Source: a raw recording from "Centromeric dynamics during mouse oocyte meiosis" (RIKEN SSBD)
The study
Confocal time-lapses of mouse oocytes, on SUMO, PIAS ligases, Sgo2 and PP2A at centromeres, and on centromeric cohesion.

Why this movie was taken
It is one of several recordings of oocytes expressing mNeonGreen-PIAS(dn)-Rec8f-CENP-C, a dominant-negative PIAS tethered to kinetochores through what is, by its name, a cleavable Rec8 fragment. A parallel set uses a fragment named non-cleavable (nc), apparently for comparison. Left panel: fluorescence, green is mNeonGreen on the fusion, magenta is H2B-mCherry (chromosomes); maximum projection of 10 planes 2.6 µm apart, so depth is lost. Right panel: transmitted light, middle plane only. 0.119 µm per pixel, field 30 µm. 145 frames, about 5.58 min apart, 0 to 803.2 min; 3 are missing and black. The stage at the first frame and any treatment times are not recorded. Whole-field jumps are probably the microscope re-centring. Images are smoothed, gamma 0.8, with one fixed contrast per channel, so a weak channel may show mostly background; bleaching is uncorrected. This is raw data not chosen for what it shows, and may be uneventful.

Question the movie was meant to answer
Where is the tethered PIAS(dn) fusion over time, and how do the chromosomes behave in an oocyte expressing it?

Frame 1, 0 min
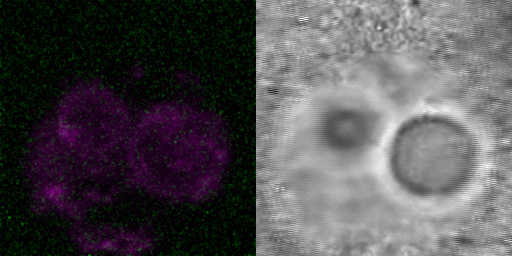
This is a fully grown mouse oocyte, apparently still arrested in prophase I. Its nucleus, the germinal vesicle, is intact: in transmitted light a smooth nucleoplasm, distinct from the granular cytoplasm, holds a large, dense, round nucleolus about 10 µm across and a smaller, out-of-focus body that is probably a second one. H2B-mCherry is faint and spread through the nucleus, with rims around the nucleoli and a few brighter clumps, so the chromosomes are still decondensed. The rims suggest partly perinucleolar chromatin, but the projection prevents firm staging.

In oocytes generally, Cdk1 activation dissolves this nucleus, chromosomes condense into bivalents, and a spindle aligns them. Separase then cleaves Rec8 on the arms, separating homologs, while Sgo2-PP2A protects centromeric Rec8 so that sister chromatids stay paired until meiosis II.

The fusion uses CENP-C to bring dominant-negative PIAS to kinetochores, presumably to block SUMOylation there; the Rec8 fragment should let separase release it at anaphase. mNeonGreen currently shows only scattered speckle like that outside the nucleus, with no convincing centromeric foci. The fusion may be barely expressed yet, or too dim to detect, so its localisation cannot be judged.

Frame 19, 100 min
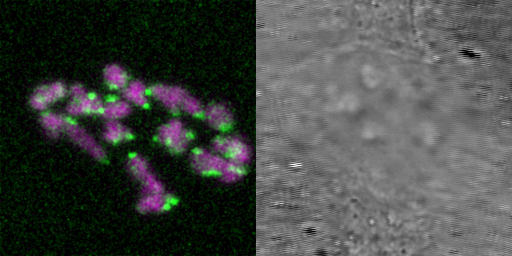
The oocyte has resumed meiosis and entered prometaphase I. The smaller body came into focus by 17 min as a clear second nucleolus, and the germinal vesicle with both nucleoli was still intact at 45 min; all were gone by 50 min, an abrupt breakdown as expected when Cdk1 activity rises. H2B-mCherry chromatin then compacted from perinucleolar clumps into separable rods and blobs, probably bivalents. They are not yet aligned, and the surrounding region stays largely free of granules, probably where the spindle is forming.

The fusion was undetectable on chromosomes at 50 min, began to appear at 56 min and formed clear foci by 61 min. A broader signal along the chromatin also rose until about 84 min, and the foci sharpened as the chromosomes separated. Foci now sit mainly at chromosome tips, sometimes at opposite ends of one body, as expected for kinetochores of homologs with near-terminal centromeres. CENP-C targeting therefore appears to work, with much signal still spread along some chromatin. Breakdown may have given the fusion access to kinetochores, since signal appeared within about 10 min of it, but rising expression and centromere compaction could also contribute. Whether PIAS activity is blocked cannot be seen.

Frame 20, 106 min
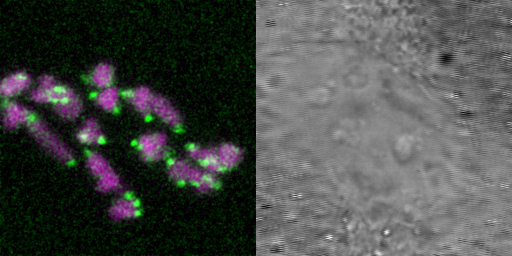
The oocyte remains in early prometaphase I, with its bivalents still being rearranged rather than gathered onto a plate. Beyond a shared drift, they move by different amounts: the chromosome set spreads by at least 2 µm, and the lowest body separates from the rod it overlapped. Early spindle microtubules and motors probably push and pull them apart, as in other mouse oocytes before stable kinetochore attachment, but tubulin is unlabelled and some of the separation could come from projection. The pale bodies in transmitted light match only some of the chromosomes, including the round central bivalent, so the others lie at other depths.

The fusion stays at the chromosome tips and margins. A streak along one right-hand bivalent gives way to more distinct foci, and the lowest body now shows three. Rotation could expose centromeres this way, so this is not evidence of new loading or sister separation. The bivalents show no clear homolog separation, and the retained foci give no sign of cleavage-dependent release.

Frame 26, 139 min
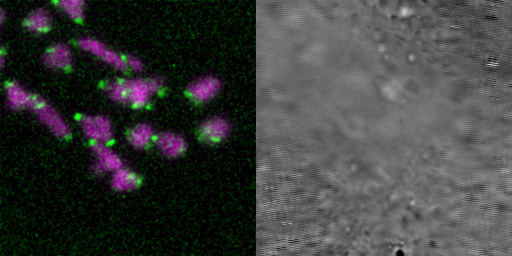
The oocyte is still in prometaphase I: its bivalents have dispersed further instead of gathering onto a plate. The crowded group on the right resolved into separate bodies by 128 min, and the set now extends past the field edge, so the chromosomes cannot be counted. Movement is not all outward: a central group disperses and gathers again, and two separate round bodies come together with a focus between them, so that pair is not a homolog separation. A growing microtubule mass may be pushing chromosomes toward its surface, as in other mouse oocytes in early prometaphase, while unstable attachments shuffle them; neither is visible here. Some bodies look rounder while two rods remain long, which could reflect differing tilt as much as compaction.

The fusion becomes more restricted to kinetochores. Its foci at chromosome tips keep their contrast, but the broader signal along the chromatin falls by nearly half between 106 and 139 min. Uniform bleaching should have dimmed both, so an excess chromatin-bound pool is probably being lost or drawn to centromeres; this is well before anaphase and does not require separase. Focus number on the lowest body fluctuates, supporting the earlier rotation explanation. Whether PIAS inhibition affects chromosome movement cannot be told.

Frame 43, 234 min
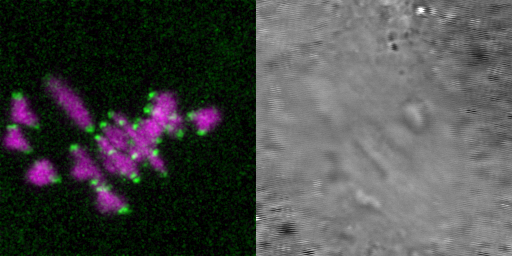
The oocyte is progressing through prometaphase I: its bivalents are acquiring a shared orientation and beginning to congress. At 156 min many surrounded a largely chromosome-free centre, resembling the prometaphase belt described in mouse oocytes, although projection could mimic this. Bodies then filled the centre, and by 190-201 min several rods lay parallel, some with the fusion at both tips. The stretched rods suggest that opposing pulls on homologous kinetochores were beginning to bi-orient them along an emerging spindle axis; the spindle itself is unlabelled.

Between 201 and 234 min the set became more compact, with a central cluster extending roughly across that axis. Alignment remains incomplete: one long rod and several outlying bodies have not joined, so this is not yet a metaphase plate.

The fusion persists as discrete foci on clustered and outlying chromosomes, with no obvious release or homolog separation. Congression has therefore begun with the tethered PIAS(dn) present, but whether it is slowed cannot be judged without a control.

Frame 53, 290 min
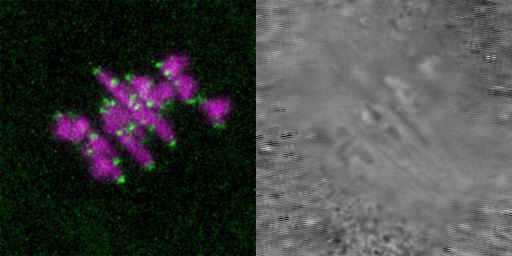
The oocyte is in late prometaphase I, with most bivalents bi-orienting along a common axis but still not held in a stable metaphase plate. At 245 min many lay as parallel rods, several with the fusion at both ends, which strengthens the idea that homologous kinetochores are being pulled toward opposite poles. Faint striations parallel to the rods in transmitted light may be spindle fibres. The central bivalents drew together by 273 min, and by 279 min a row of foci lined one face of the cluster; by 290 min rods again projected from both faces. Alignment is therefore reversible, probably because attachments are still being corrected and chromosomes oscillate.

The far-left body drifted inward, bringing the left-hand stragglers close to the main group. A right-hand body remains apart, toward the end of the band rather than a pole, so it may lie at the spindle's periphery.

The fusion persists on kinetochores, and homologs show no coordinated separation, so there is no sign of anaphase or separase-dependent release yet.

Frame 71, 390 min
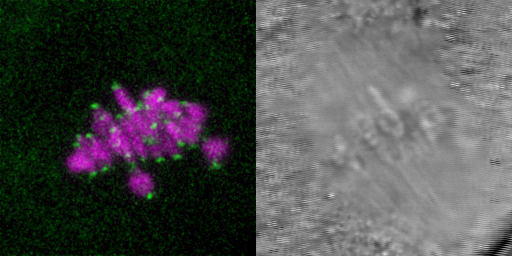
The oocyte is still aligning its bivalents: it came close to a metaphase plate, then partly lost that order. By 324-340 min the stragglers had drawn in and the bivalents formed a band of parallel rods, with the fusion along both faces, as expected for bi-oriented homologs. From 357 min bodies left the band again. One stood off the upper face at 374 min, and by 390 min another lay off the opposite face, its brightest focus facing away from the plate. Both were probably pulled poleward through unbalanced attachments, but univalents from early homolog separation cannot be excluded. The rest remain clustered, so this is not anaphase.

Clearer striations along the rods in transmitted light support the inferred spindle axis. A dark edge beyond the lower end at 390 min may be the oocyte surface, hinting at spindle migration toward the cortex.

The fusion persists at kinetochores, without obvious release. About 5.7-6 h after nuclear breakdown, the absence of anaphase does not itself show a delay.

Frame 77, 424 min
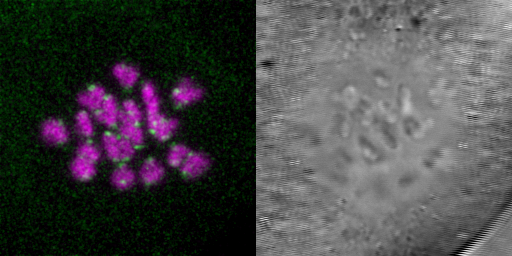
The oocyte's metaphase-like band opens into a broad array of separate bivalents, probably in large part because the spindle is turning toward the optical axis. The length of the set stays at 18-19 µm, as it was at 340 min, while its width grows from about 8 to 12-13 µm, which is how a disc-shaped plate looks as it turns face-on. The transmitted-light striations fade over the same period, as they would if spindle fibres were pointing more nearly along the line of sight. Gaps open throughout the cluster by 424 min, only a few rods still share an axis, and the fusion no longer lines two opposite faces. True scattering also contributes: by 407 min bodies stand off at the top and both sides, and several outlying bodies carry a focus facing the group, unlike the poleward-facing one at 390 min, so some kinetochore attachments may be weak or being reset. A projection cannot apportion the two.

Roughly 17-20 bodies are distinguishable, close to the 20 bivalents of a mouse, which argues against wholesale homolog separation, though overlap could hide some univalents. The fusion remains as foci, some dimmer, without coordinated release. Whether tethered PIAS(dn) disturbs alignment needs a control. The dark edge is now clearly the oocyte surface.

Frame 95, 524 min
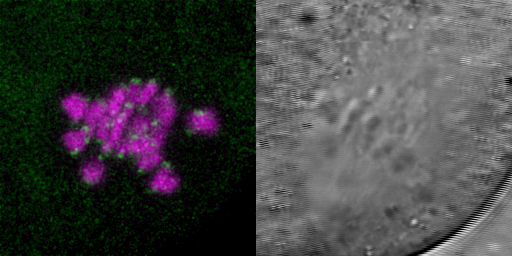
The oocyte keeps its bivalents in a broad array until about 508 min, then begins to re-form a band. From 430 to 508 min the set holds a nearly constant footprint, 17-19 µm long and 13-15 µm wide, instead of spreading further. At 457 min roughly 18-19 bodies are distinguishable, which again argues that most homologs remain paired, and bivalents across nearly the whole set are resolved together in the single transmitted-light plane. Chromosomes scattered in depth would not all lie there, so the array is probably a plate seen largely face-on. Several bodies look round, one with a focus over its centre, as end-on bivalents would. Some rods still lie in the image plane, so the tilt is incomplete or some bivalents are misoriented.

From 474 min rods bend and line up, and by 508 min several lie parallel, probably as the spindle turns back. One slender body reaches about 8 µm, either a bivalent stretched by opposing kinetochore pulls or two bodies end to end. The main group then compacts by 524 min, with foci along parts of both faces, consistent with bi-orientation. Five bodies stay outside, several with foci facing the group, so their attachments may be uncorrected.

The fusion remains at kinetochores without coordinated release, and no anaphase is visible about 8 h after nuclear breakdown. Persistent misalignment could keep the spindle checkpoint active, but a PIAS(dn) effect needs the control.

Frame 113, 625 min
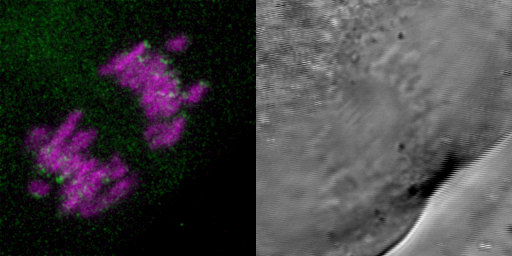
The oocyte has entered anaphase I, between 619 and 625 min, about 9.5 h after nuclear breakdown and close to the 534 ± 79 min after meiotic resumption reported for unmanipulated mouse oocytes (PMC8629431). From 541 min the stragglers drew in and bivalents lay in a band, with foci often lining opposite faces, as improved bi-orientation would produce. The band was uneven but still single at 619 min, when a small body had already left each face. One interval later it had split into two sets with centres about 13 µm apart. Separase has probably cleaved arm Rec8, freeing homologs to move poleward. No chromosome visibly lags between the sets. Small bodies of nearly equal size still lead both sets; they may be the homologs of one bivalent that came apart just ahead of the rest, although single chromatids cannot be excluded.

The fusion persists on both sets in similar numbers of foci, with many on the poleward sides. Its total signal on chromosomes does not drop as the homologs part, so there is no abrupt release at this point; the fragment may be protected, or its cleavage slow or partial.

The oocyte surface bends inward beside the midzone, probably beginning the polar-body furrow.

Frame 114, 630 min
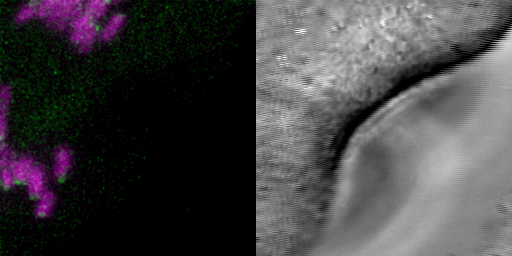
The oocyte is pressing on through anaphase I and starting to divide: both chromosome sets move further apart while its surface folds in beside the midzone. The narrowest gap between the sets roughly doubles, from about 3.5 to 7.5 µm, in one interval, as spindle elongation and poleward pulling would produce. No chromatin bridges the visible gap, so arm cohesion between homologs appears resolved there. The surface bend is now a sharp indentation pointing between the sets, which supports the polar-body furrow suggested at 625 min; actomyosin contraction probably drives it.

The fusion still marks the poleward tips of several chromosomes in the lower set, including a separate one near the furrow, probably a dyad led by its kinetochores. Release has therefore not been completed. The recentred field cuts off the other set's poleward face and part of this one, so total loss and stragglers cannot be judged.

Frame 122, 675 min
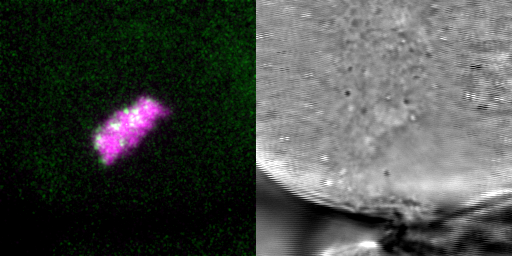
The oocyte is finishing anaphase I and probably completing polar-body division, while its retained chromosomes pack into a dense bar instead of decondensing. The set now in view is the one from the deeper cytoplasm; the other has left the field. At 636 min its chromosomes still trailed as separate rods, several with the fusion at the poleward tip, as expected for kinetochore-led dyads. By 647 min they had closed up, so those outliers were not lost. From 653 min the bar tilted, probably as the late spindle turned.

A granule-poor zone extends from the bar to a crumpled junction at the surface, probably the midzone leading to the closing furrow; abscission is not visible.

The fusion persists in clear foci, mainly on the face away from the furrow, about 50 min after separation. Its signal on this set rises more than twofold from 641 to 675 min, while H2B-mCherry also brightens. Packing, refocusing or a shallower position could explain much of this, but newly loaded fusion could add to it. The persistence argues against wholesale release at anaphase I. In mouse oocytes, endogenous Rec8 close to kinetochores stays protected by Sgo2 until late telophase I and is cleaved only then (PMC8629431), so protection may be delaying cleavage of the fragment; inefficient cleavage is the alternative. Sister cohesion itself is unresolved.

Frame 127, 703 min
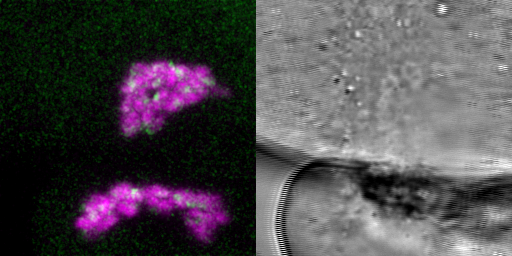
The oocyte has extruded its first polar body, and its retained chromosomes are loosening from the compact bar, probably as it moves from telophase I toward assembling the meiosis II spindle. A rounded cell with its own surface now lies beyond a continuous-looking boundary and holds the other chromosome set as a curved band; final abscission is not resolved. The retained set broadens, mainly from 692 min, from about 4.5 to 8-9 µm across, with separate blobs, a small central gap and dimmer H2B-mCherry. The blobs remain condensed, as expected where Cdk1 activity rises again without an intervening nucleus. The set may also be turning face-on, which would spread it and its foci without true dispersal.

The fusion persists on both sets, strengthening the case against complete release at anaphase I. Its foci look weaker by 703 min, but H2B-mCherry dims too, so late loss cannot be concluded. Sister separation is not resolvable in these crowded sets.

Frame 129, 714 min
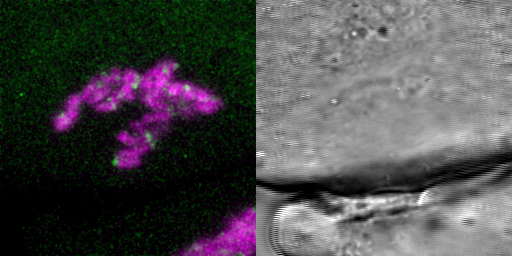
The retained chromosomes are now truly spreading, probably in early prometaphase II, as the oocyte builds its second spindle without a nucleus between divisions. The crowded cluster opens into a hollow arrangement by 708 min, then into an arch about 20 µm wide with an arm reaching toward the polar-body side by 714 min. Turning face-on, which I raised at 703 min, cannot alone explain this. Chromatin stays condensed, and the granule-poor cytoplasm beneath the arch may hold microtubules pushing chromosomes outward, although tubulin is unlabelled.

The polar-body chromosomes shift sideways well over 10 µm relative to the retained set by 708 min, so the polar body is probably rolling or changing shape against the oocyte; abscission remains unproven.

The fusion persists in fewer, distinct foci, including one at the outer tip of the arm. Spreading may separate the foci and weaken overlap, so loss is not established. Individual sisters remain unresolved, so spreading is not evidence of premature sister separation.

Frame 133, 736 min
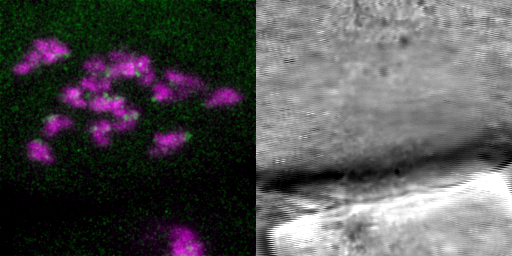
The oocyte is in prometaphase II, and its retained chromosomes are breaking up into separate bodies rather than gathering on a metaphase II spindle. One body stood well apart by 720 min, the arch fragmented by 725-731 min, and by 736 min the set spans about 27 µm, with a central group around small gaps. Growing microtubules and unstable kinetochore attachments could drive this scattering, but the spindle is unlabelled.

About 13-16 bodies are distinguishable. That is below the 20 dyads expected, so wholesale separation into some 40 chromatids is not evident, although overlap could hide single chromatids from weakened centromeric cohesion.

The fusion remains in discrete, often dim foci at the ends of several bodies, some facing the group and one facing outward. Kinetochore tethering therefore persists about two hours after anaphase I.

The polar body's chromosomes rearrange from an open curve at 725 min into a denser clump, partly outside the field. Its sharper edges show a distinct cell pressed against the oocyte.

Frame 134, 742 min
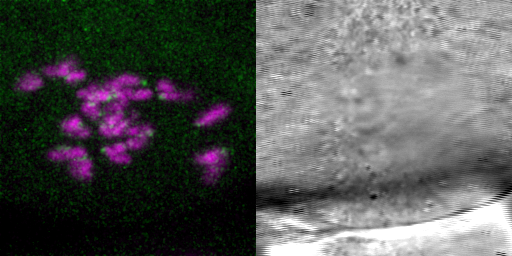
The oocyte is still in prometaphase II: its chromosomes are exchanging positions without forming a metaphase plate. Beyond a shared drift of about 3 µm, the two lower left-hand bodies come together and the central group closes most of its gap, while the upper left-hand cluster opens into two bodies. The set spans about 25 µm, barely less than before. Such mixed movement fits kinetochores making and losing unstable microtubule contacts, although rotation could contribute. The cluster that opens probably held two overlapping dyads, but sister separation cannot be excluded.

Faint oblique striations now cross the granule-poor cytoplasm, roughly parallel to a slender right-hand chromosome. They may be early spindle fibres, but nothing labels tubulin.

The fusion remains as dim foci at the ends of several bodies, so kinetochore tethering continues without clear further loss. The polar body's chromosomes have left the field as it shifts, so their fate cannot be judged.

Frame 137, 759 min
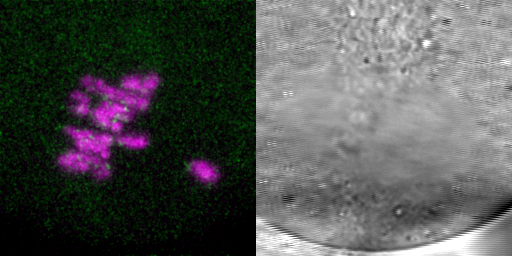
The oocyte is progressing through prometaphase II: most retained chromosomes now congress, reversing the scattering seen up to 742 min. The left-hand stragglers draw in by 747-753 min and, despite gaps that open transiently, the main group becomes a rough band about 12 µm across by 759 min. The slender right-hand chromosome, its focus facing the group at 747 min, then crosses most of the roughly 12 µm between them, mainly after 747 min, ending with one tip against the band. This suggests kinetochore-led transport along microtubules. One body, also with a focus facing inward, remains apart and only begins to close by 759 min.

Faint striations now run more nearly along this rod and across the band, roughly parallel to the oocyte surface, suggesting an emerging spindle axis. Gaps and the straggler mean there is no metaphase II plate yet.

The fusion remains as dim foci, many now inside the band, as expected if centromeres gather near its midline, although projection could mix depths. Congression therefore proceeds with the fusion still tethered; sister cohesion remains unresolved.

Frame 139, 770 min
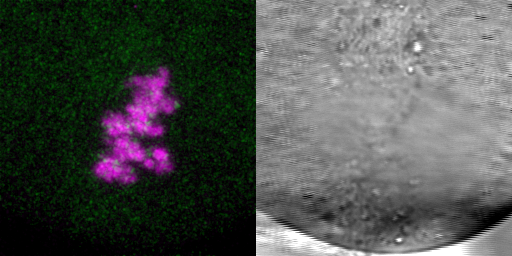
The oocyte is nearing metaphase II: its last obvious straggler joins the others, and the rough band narrows into an uneven early plate. The straggler closes a gap of about 5 µm in 11 min, moving fastest before 764 min with its fusion focus leading. This strengthens the case for kinetochore-led congression along microtubules. The slender chromosome is no longer distinguishable as a separate rod, so it has probably merged with the band, now roughly 14 µm long.

Smooth, faintly striated cytoplasm flanks both sides of the band, supporting a spindle lying roughly parallel to the oocyte surface. Balanced pulls on sister kinetochores probably hold chromosomes near its middle. Alignment remains imperfect: one small body stood off at 764 min with its focus facing outward, then drew back in, perhaps a dyad oscillating or a single chromatid.

The fusion persists as mostly dim foci within and beside the band, so tethering does not prevent congression. Crowding hides sister pairs, leaving centromeric cohesion untested.

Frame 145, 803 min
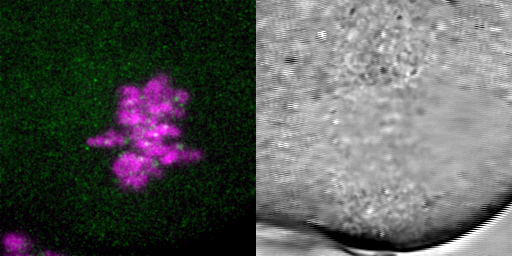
The oocyte is holding its chromosomes in a metaphase II-like band, consistent with an approach to metaphase II arrest, and shows no anaphase II. The band stays about 12-14 µm long but does not tighten further: rods project from both faces, one persisting from 775 min while another swings outward after 786 min. By 798 min several lie parallel along the inferred spindle axis. Many fusion foci sit inside the band, and by 803 min one marks the inner end of the left-hand rod, as expected for dyads whose near-terminal centromeres are held at the midline while microtubule-based forces push their arms poleward. Some foci remain near the edges, so alignment is incomplete.

The fusion therefore still marks kinetochores about three hours after anaphase I, though dimly. Polar-body chromosomes re-enter the field as a condensed clump.

The retained chromosomes show no wholesale scattering, which suggests much centromeric cohesion survives, but sisters are unresolved and single chromatids could be hidden. Any PIAS(dn) effect still needs the control.

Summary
The oocyte completes meiosis I and approaches metaphase II. Its germinal vesicle is intact at 45 min and gone by 50 min, presumably through Cdk1 activation, and chromatin condenses into probable bivalents by 100 min. The bivalents disperse, then begin congressing at 190-234 min, probably as an unlabelled spindle bi-orients homologous kinetochores. A near-plate at 324-340 min loses several bivalents from its faces by 390 min, then broadens into an open array at about 424-508 min while keeping its length, probably mainly because the spindle tilts toward the viewer, and is seen as a side-on band again by 541-608 min. Between 619 and 625 min, about 9.5 h after nuclear breakdown, two sets separate, as expected when separase cleaves arm Rec8. The surface furrows by 630 min, and a polar body is evident by 703 min. The retained chromosomes stay condensed with no visible nucleus, scatter in prometaphase II at 708-742 min, then congress from 747 min. By 803 min they hold an uneven band without anaphase II, consistent with enough surviving centromeric cohesion for biorientation, although sisters are never resolved.

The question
The movie answers this partly. The fusion is absent from chromosomes at 50 min, forms foci by 61 min, and marks probable kinetochores at bivalent tips throughout meiosis I; a broader signal along the chromatin fades early, mostly by about 160 min. Focus brightness then declines gradually through meiosis I, with no step when the homologs part. Foci remain on both sets at 625 min and on retained chromosomes to 803 min, at about 60% of their pre-anaphase contrast above noise. This oocyte therefore shows no abrupt or complete release; slow or partial cleavage, bleaching and new loading cannot be separated. Chromosomes align unsteadily, separate without a visible bridge, and realign in meiosis II. Sibling movies offer a cleavage comparison, but none lacks the PIAS(dn) fusion, so the movie cannot show whether PIAS was inhibited, whether any instability results from it, or whether single chromatids are present.

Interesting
1. The fusion outlasts anaphase I here more than in two sibling oocytes with the cleavable fragment, where foci fade to the noise level in meiosis II, one during anaphase and one later, after telophase. Retention here resembles a non-cleavable sibling that divided. Diffuse cytoplasmic mNeonGreen does not settle it: it rises steadily before anaphase, and in the non-cleavable siblings too, so continued translation is a likely source. Endogenous Rec8 near kinetochores is cleaved only in late telophase I (PMC8629431), so late release is plausible. Confidence is high for retention and low for its cause. Quantify foci in three dimensions across both sets, with cycloheximide or separase inhibition.

2. The open array at 424-508 min is 17-19 µm long, like the earlier side-on band, and its bivalents lie largely in one focal plane. One cleavable-fragment sibling shows a similar disc of separate bivalents before its plate is seen side-on. Spindle tilt is therefore the better explanation, with some real misalignment in the outlying bodies. Confidence is moderate. Image labelled tubulin in three dimensions, test cold-stable attachments, and compare tethered wild-type PIAS and untethered PIAS(dn).

3. A small body leaves each face of the band at 619 min, one interval before the sets separate, and bodies of nearly equal size lead both sets at 625 min. They could be homologs of one early-separating bivalent or single chromatids from weakened centromeric cohesion. Outliers of the set that stayed in the oocyte closed up with it by 647 min, which favours ordinary dyads only weakly. Confidence in either identity is low. Count centromeres in metaphase II spreads, and stain for Sgo2 and Rec8.

